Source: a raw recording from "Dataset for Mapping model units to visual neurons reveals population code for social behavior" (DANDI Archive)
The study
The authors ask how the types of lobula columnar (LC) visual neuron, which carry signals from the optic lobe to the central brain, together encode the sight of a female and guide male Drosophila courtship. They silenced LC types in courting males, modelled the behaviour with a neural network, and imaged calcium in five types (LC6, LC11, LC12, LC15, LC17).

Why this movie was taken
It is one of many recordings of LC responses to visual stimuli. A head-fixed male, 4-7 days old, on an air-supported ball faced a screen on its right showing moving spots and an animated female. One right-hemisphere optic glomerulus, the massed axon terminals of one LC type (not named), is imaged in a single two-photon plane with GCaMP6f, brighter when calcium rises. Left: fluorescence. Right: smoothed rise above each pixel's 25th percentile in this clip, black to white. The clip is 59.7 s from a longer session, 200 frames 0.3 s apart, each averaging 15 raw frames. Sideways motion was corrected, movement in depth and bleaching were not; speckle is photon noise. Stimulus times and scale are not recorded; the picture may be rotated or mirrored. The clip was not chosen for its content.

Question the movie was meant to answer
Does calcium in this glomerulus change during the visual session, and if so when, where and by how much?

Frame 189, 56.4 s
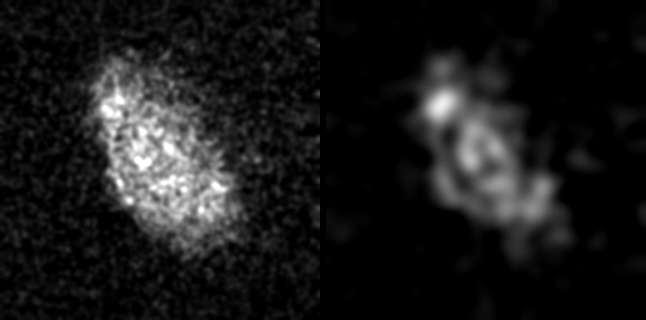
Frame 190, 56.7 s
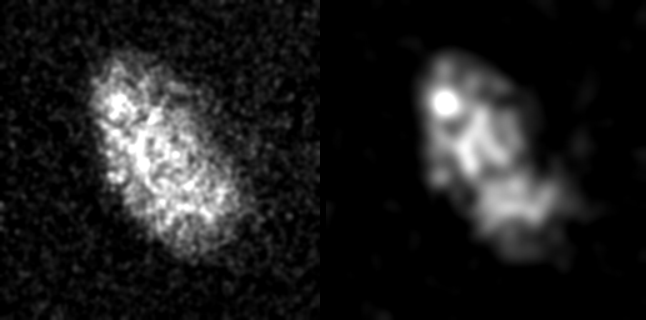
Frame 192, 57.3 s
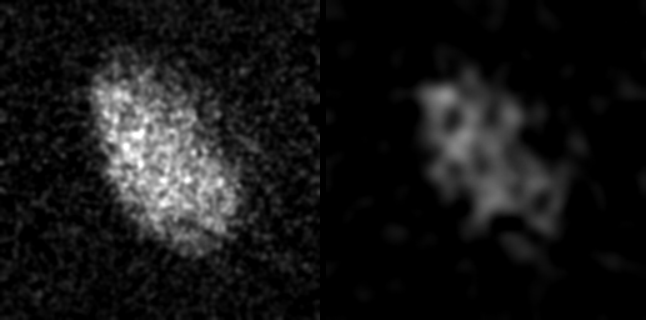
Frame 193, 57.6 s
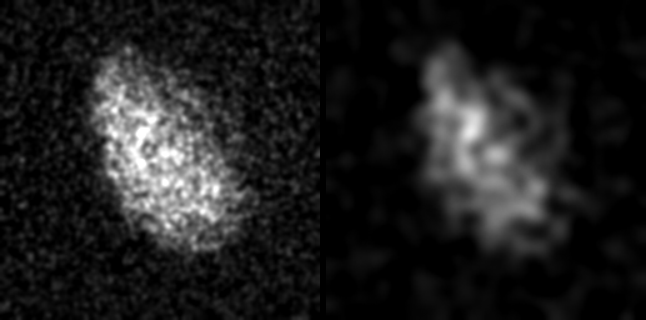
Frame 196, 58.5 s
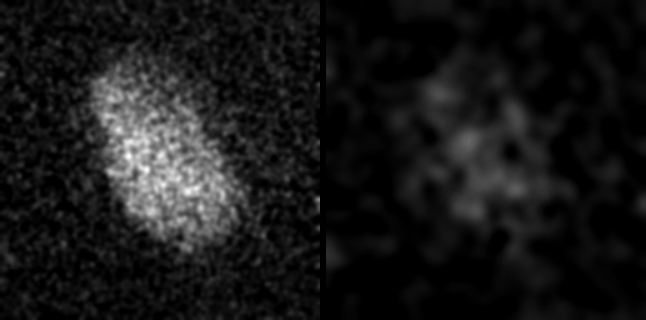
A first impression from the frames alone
Recruitment order of two terminal sites appears to reverse between the two peaks of the third response. Seen: at 56.4 s the compact site is already the strongest, and the middle band fills in at 56.7 s. At 57.0 s the compact site has begun to fade while the middle holds. When calcium rises again at 57.6 s the middle band leads and the compact site gains little, joining fully only at 57.9 s. The sequence is therefore compact, middle, then middle, compact. Inference: a feature that crosses neighbouring receptive fields and comes back would give this mirror order, and would require some spatial order among these terminals. A competing idea is short-term depression: the cells driven hardest at 56.7 s need longer to respond again. Each lag is only about one frame, and the middle stays brightest at 58.2 s, which a simple return path does not predict.

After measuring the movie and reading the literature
Two flashes of activity, no reversed order
A patch of fly visual nerve endings lights up twice within two seconds, and in this one event its parts rise together both times as far as 0.3-second frames can show; why there are two flashes is not known, though stray screen light hints that a dark picture came and went.

The glomerulus brightens twice between 56.4 and 58.2 s. The first reader saw the compact site lead the first rise and the middle band lead the second, and suggested an object crossing the view and coming back. The raw 50 Hz frames and stimulus times that would settle this are missing.

The two peaks are real in this one response, one of three in the clip. The signal reaches 23.2 raw units above quiet level at frame 190, falls to 10.8 at 192 and returns to 20.9 at 194, quiet sd 1.2. The reversal is not established: 0 of 1. With sites placed on the separate response at 45 s, the compact-to-middle ratio is 1.30±0.22 at 189 and 0.85±0.17 at 193, the direction the reader saw. A constant ratio nevertheless fits all seven frames, and noise gives as large a swing in 22% of synchronous simulations. Circles placed by eye give the compact site the higher signal at 193. Both signs reverse in 53% of 81 overlapping placements.

Over 36 blocks, one map times one time course explains the event (p=0.96), while three other movies need a second. Injected one-frame mirrored lags are detected in 82-100% of runs, half-frame lags in 5-50%. Fitted lag is best at zero, and one frame worsens chi2 by 49. The two-site test alone does not exclude one frame (P=0.064). Lags below half a frame remain untested. The map resembles that at 45 s, with 21 of 35 frame pairs correlated at 0.60 or more, though weak frames fall to 0.15. The same terminals are apparently driven together each time.

Light far from tissue falls evenly during frames 189-192 and is back at 193. Four of five other movies have deeper dips, and the study showed dark looming or expanding spots for 2 s. I infer stray screen light reporting a dark object, with the second peak as grey returns. This is only a lead: strong brightness follows 2 of 6 dips in other movies, and began before the dip ended in both. Turner and colleagues saw no response to uniform flashes. The next stimulus or another phase of the same one could be the cause.

Averaging 15 raw frames, smoothing and a saturating display could together create the impression of order. The source paper sums each glomerulus and, in passages read, says nothing of order inside it. Wu and colleagues, the nearest paper, found no detectable axonal retinotopy for most LC types. Nothing new is established here.

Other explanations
1. There-and-back sweep across ordered terminals, about 3%. For: nominal order in one placement of sites. Against: no significant reversal in 1 event; one-frame mirrored lag disfavoured; one background dip with an abrupt end. Not excluded by timing: the shortest there-and-back pass of 'vary female' stimuli is 50 of 300 frames in 10 s, about 1.7 s.
2. Depression of the hardest-driven site, about 5%. For: compact 44.0±5.4 at peak two vs 52.8±5.6 at peak one. Against: about 1 sd, and constant ratio to middle.
3. Onset of the next stimulus as cause of peak two, about 25%. For: sequences follow one another. Against: rise is visible at 57.6-57.9 s, within 0.3 s of light return, while 400 ms grey would put onset near 57.9-58.0 s; frame timing is coarse.
4. Two phases of one stimulus, or spontaneous or state-linked activity, about 25%: no test possible without logs.
5. Stray light making the double peak, under 3%: change about 2 units against about 21 after subtraction.
6. Depth motion, about 3%: map matches the response at 45 s; depth not measured.
Shares for 3 and 4 and the 45% concern the cause of the two peaks; the others concern the order or an artefact.

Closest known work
Nearest: PMC5293491 (Wu 2016; passages opened): most LC axons show no detectable retinotopy in their glomerulus; LC9 shows a little and LC10 more; looming evokes responses in several axons spanning LC6 and LC16 glomeruli. Same: distributed activation without an obvious map. Differs: no recruitment order over two peaks in passages read. Left as new: nothing established.
PMC7744102 (Morimoto 2020; passages opened): LC6 glomerulus without discernible retinotopy by light microscopy, yet downstream cells read out space; putative bouton receptive fields imaged. Differs: known stimuli, no order test seen.
PMC9651947 (Turner 2022; passages opened): dark spots and looms drive many glomeruli, uniform flashes drive none; projector light filtered to limit bleed-through. Differs: whole-glomerulus responses.
PMC9849133 (abstract only): retinal position converted into synaptic gradients of VPN outputs.

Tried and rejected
Sites by eye versus sites from an independent response, 81 placements, noise bars, simulated synchronous and mirrored lags, lag fit, block rank test with gradient and local injected lags and other movies as positive controls. Early fractions at the two rises correlate 0.13 over blocks and 0.04 over 163 points, neither the negative value that a mirrored order predicts, but noisy. Stray light, lateral shifts and repeated frames checked. A general offset response was weakened by the dip count, 2 of 6. True dip depth in other movies could not be measured because black pixels clip. Could processing produce the claim? Yes: 15-frame averages hide lags below 0.3 s and leave single-frame noise, the right panel is smoothed and saturates at 46 raw units, and the 59.7 s excerpt holds a single double response. Searches gave no closer case.

